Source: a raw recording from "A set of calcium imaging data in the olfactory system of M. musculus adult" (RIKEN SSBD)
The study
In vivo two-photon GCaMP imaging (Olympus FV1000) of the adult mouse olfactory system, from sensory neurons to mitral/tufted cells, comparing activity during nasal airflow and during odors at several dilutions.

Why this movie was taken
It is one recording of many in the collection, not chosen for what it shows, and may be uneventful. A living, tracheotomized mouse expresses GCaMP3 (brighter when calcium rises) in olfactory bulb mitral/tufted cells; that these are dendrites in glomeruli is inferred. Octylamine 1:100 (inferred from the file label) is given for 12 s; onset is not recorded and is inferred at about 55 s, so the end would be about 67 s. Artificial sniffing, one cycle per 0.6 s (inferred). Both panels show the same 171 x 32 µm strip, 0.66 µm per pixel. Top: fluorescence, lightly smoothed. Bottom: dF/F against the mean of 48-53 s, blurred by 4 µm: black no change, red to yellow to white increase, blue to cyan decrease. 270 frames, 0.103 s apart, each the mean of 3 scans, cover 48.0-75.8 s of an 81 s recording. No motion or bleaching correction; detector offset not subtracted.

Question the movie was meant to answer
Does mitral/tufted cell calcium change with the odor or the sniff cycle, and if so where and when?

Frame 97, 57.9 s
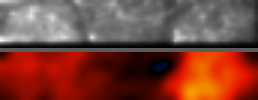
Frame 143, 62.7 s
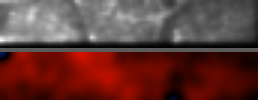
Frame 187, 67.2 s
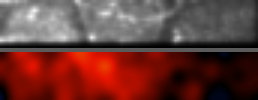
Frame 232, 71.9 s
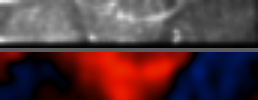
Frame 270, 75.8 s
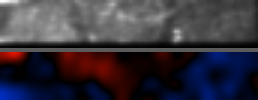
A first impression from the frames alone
The middle glomerulus changes its place in the sniff cycle during the odor and does not change back. Seen, as measured in the notes: before odor the middle and first glomeruli peak nearly together. From about 60.3 s the middle peaks nearly half a cycle away, while the first keeps its phase, and the new timing lasts to the end although the amplitude is back near baseline. The kymograph shows the middle pulsing at the sniff period throughout. Mitral and tufted cells are known to differ in sniff phase, but here one glomerulus changes phase while its neighbour does not. Inference: odor-driven input may replace airflow-driven input, inhibition may be newly timed by neighbours, or a different subset of cells (mitral versus tufted) may dominate the signal. Persistence after the odor suggests either residual odor or a lasting change in the circuit.

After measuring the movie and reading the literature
Odor flips one glomerulus's timing within the sniff
In 4 of 4 trials from one mouse, a few seconds into a strong octylamine exposure one glomerulus in the olfactory bulb switches to pulsing on the opposite half of the sniff while its neighbor keeps its timing, and it stays switched for about 8 s after the odor should have ended, although each of the four trials starts with the original timing.

The cause is untested: there is no blank trial, other odor, nasal odor trace or sensory-axon recording, and the movie stops before any recovery. What is seen is one glomerulus in one animal, in 4 of 4 trials.

In clean air the first and middle glomeruli pulse together, once per artificial sniff, and the third is nearly silent. When octylamine arrives the first brightens and the middle gives a transient, both still in phase. The third responds about two seconds later. The middle's rhythm then weakens and, 3.2-4.4 s after the first glomerulus's rise, reappears half a cycle away. Around the inferred odor end the middle brightens strongly, decays over several seconds, and keeps the new timing to the end of the movie.

Counted in separate short windows, the middle is in its old half-cycle in 28 of 28 before odor and 8 of 8 just after onset, then in the new half-cycle in 24 of 24 late and 28 of 28 after odor. The first glomerulus stays in its old half-cycle in 27 of 28, 24 of 24 and 26 of 28. A neighbor in the same image that does not shift argues against a clock slip, a camera effect or a general airflow change; its rhythm after odor is weak. The phase switches at the middle's edge within about 5 um in 4 of 4, and removing motion leaves it unchanged.

Troughs are not deeper than before odor while peaks are higher, so activity was added at what had been the quiet part of the sniff; inhibition at the old peak is not enough alone. I first read the loss of amplitude at the flip as two drives cancelling. A simulation shows that the long window makes such a null by itself; with short windows a real fade remains in 3 of 4 trials, not in FOV1_10. The best reading, at about 55%, is odor-evoked input at the opposite phase that declines slowly after the valve closes, perhaps with a change in which cells dominate. A lasting circuit change is unlikely: all four trials begin in the old phase.

As a kind of event this is expected. The nearest paper I opened reports odor advancing putative mitral spikes by about 60 ms (PMC7378796). The probable source paper, which could not be opened, is about odor identity coded by phase. What is left as possibly new is the delayed half-cycle switch within one exposure and its persistence for about 8 s after the inferred odor end.

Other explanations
1. Inhibition re-times the same cells, with a tonic rise in excitation. About 20%. For: the middle is low near when the third glomerulus rises (57-58 s). Against: R is below baseline after 67 s while the new phase persists; troughs do not deepen, 4/4. Neighbors outside the strip are unseen.
2. A different subset (mitral versus tufted) dominates the pooled signal. About 15% as main cause; compatible with the best reading. For: these classes lock to different sniff phases. Against: every subregion flips alike, 4/4, though neuropil mixes cells. Untested.
3. Lasting circuit change outliving the trial. Under 5%: 4/4 trials start in the old phase. Trial order and interval are not recorded.
4. Sniff-clock slip or general airflow change. Under 3%: L stays in its half-cycle in 24/24 windows at 61-67 s and 26/28 after.
5. Motion, focus or neighbor light. Under 2%: phase survives motion regression and removal of L and R late and post; R is flat after 68 s.
6. Indicator kinetics. Under 2%: half a cycle is 0.3 s, and the post-odor phase holds while level falls from about +60-80% to about +10%.

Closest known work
Nearest opened: PMC7378796. Single cells; mitral and tufted cells sit at different sniff times; excitatory odors advance putative mitral spikes from 269 to 207 ms after inhalation, tufted timing unchanged. Same: odor-evoked shift within the sniff. Left as new against it: a half-cycle switch of a whole glomerulus, seconds into one exposure, that lasts after the odor.
Probably closer but not opened: Iwata et al. 2017 (no PMC text), by title odor identity coded by phase, probably these very trials. It may already show the shift; persistence unknown.
PMC6597857 (passages): artificial inhalation; delayed responses and some inhalation-linked suppression, also with clean air. No switch during one exposure in passages read.
PMC8059884 (passages): glutamate input can rise slowly and return slowly after offset, odor- and glomerulus-specific. No phase reversal in passages read.
PMC8578712 (passages): blockers delay some inhalation-linked tufted transients by about 255 ms; drug-induced.
PMC3432043 (passages): odor alters respiration-linked membrane oscillations in rat mitral/tufted cells; persistence not seen in passages read.
PMC3578271 (passages): OFF responses, 2% of glomerular regions; resembles the rise at odor end, not the phase change.
PMC3610170, PMC4672005, passages: sniff-linked glomerular calcium; adaptation effects on sniff-timed responses. No such switch in passages read.
PMC3027679: only methods text returned.
Patterson et al. 2013 odor afterimage: title only, not available.

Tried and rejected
Rejected as causes: sniff-locked motion (regressed out), drift (at most 0.23 px), saturation (0.03%, main movie), neighbor bleed-through, clock error (free fits mostly 1.64-1.68 Hz; M-L is clock-free), off-frequency noise, pre-odor drift toward the new phase.
Averaging and excerpting: each frame averages 3 scans over 0.103 s, about a sixth of a cycle, which lowers amplitude slightly but cannot reverse one glomerulus against another. A rhythm near 8 Hz (such as heartbeat) would alias to this frequency; averaging would cut it strongly and it would not invert one glomerulus alone (inference; raw scans not available). The dF/F display was not used. The excerpt stops 5 s before the recording ends, so 'does not change back' holds only to 75.8 s.
Withdrawn: the near-zero amplitude at the flip as proof of cancellation, because the long window makes one.
Undecided: advance or delay (the sliding phase falls through the crossing in FOV1_7 and rises in the main movie and FOV1_10); waveform shape, as the second harmonic is too weak. Flip time seemed to follow R's rise, but n is 4 and both follow odor onset. One script failed and was rerun.

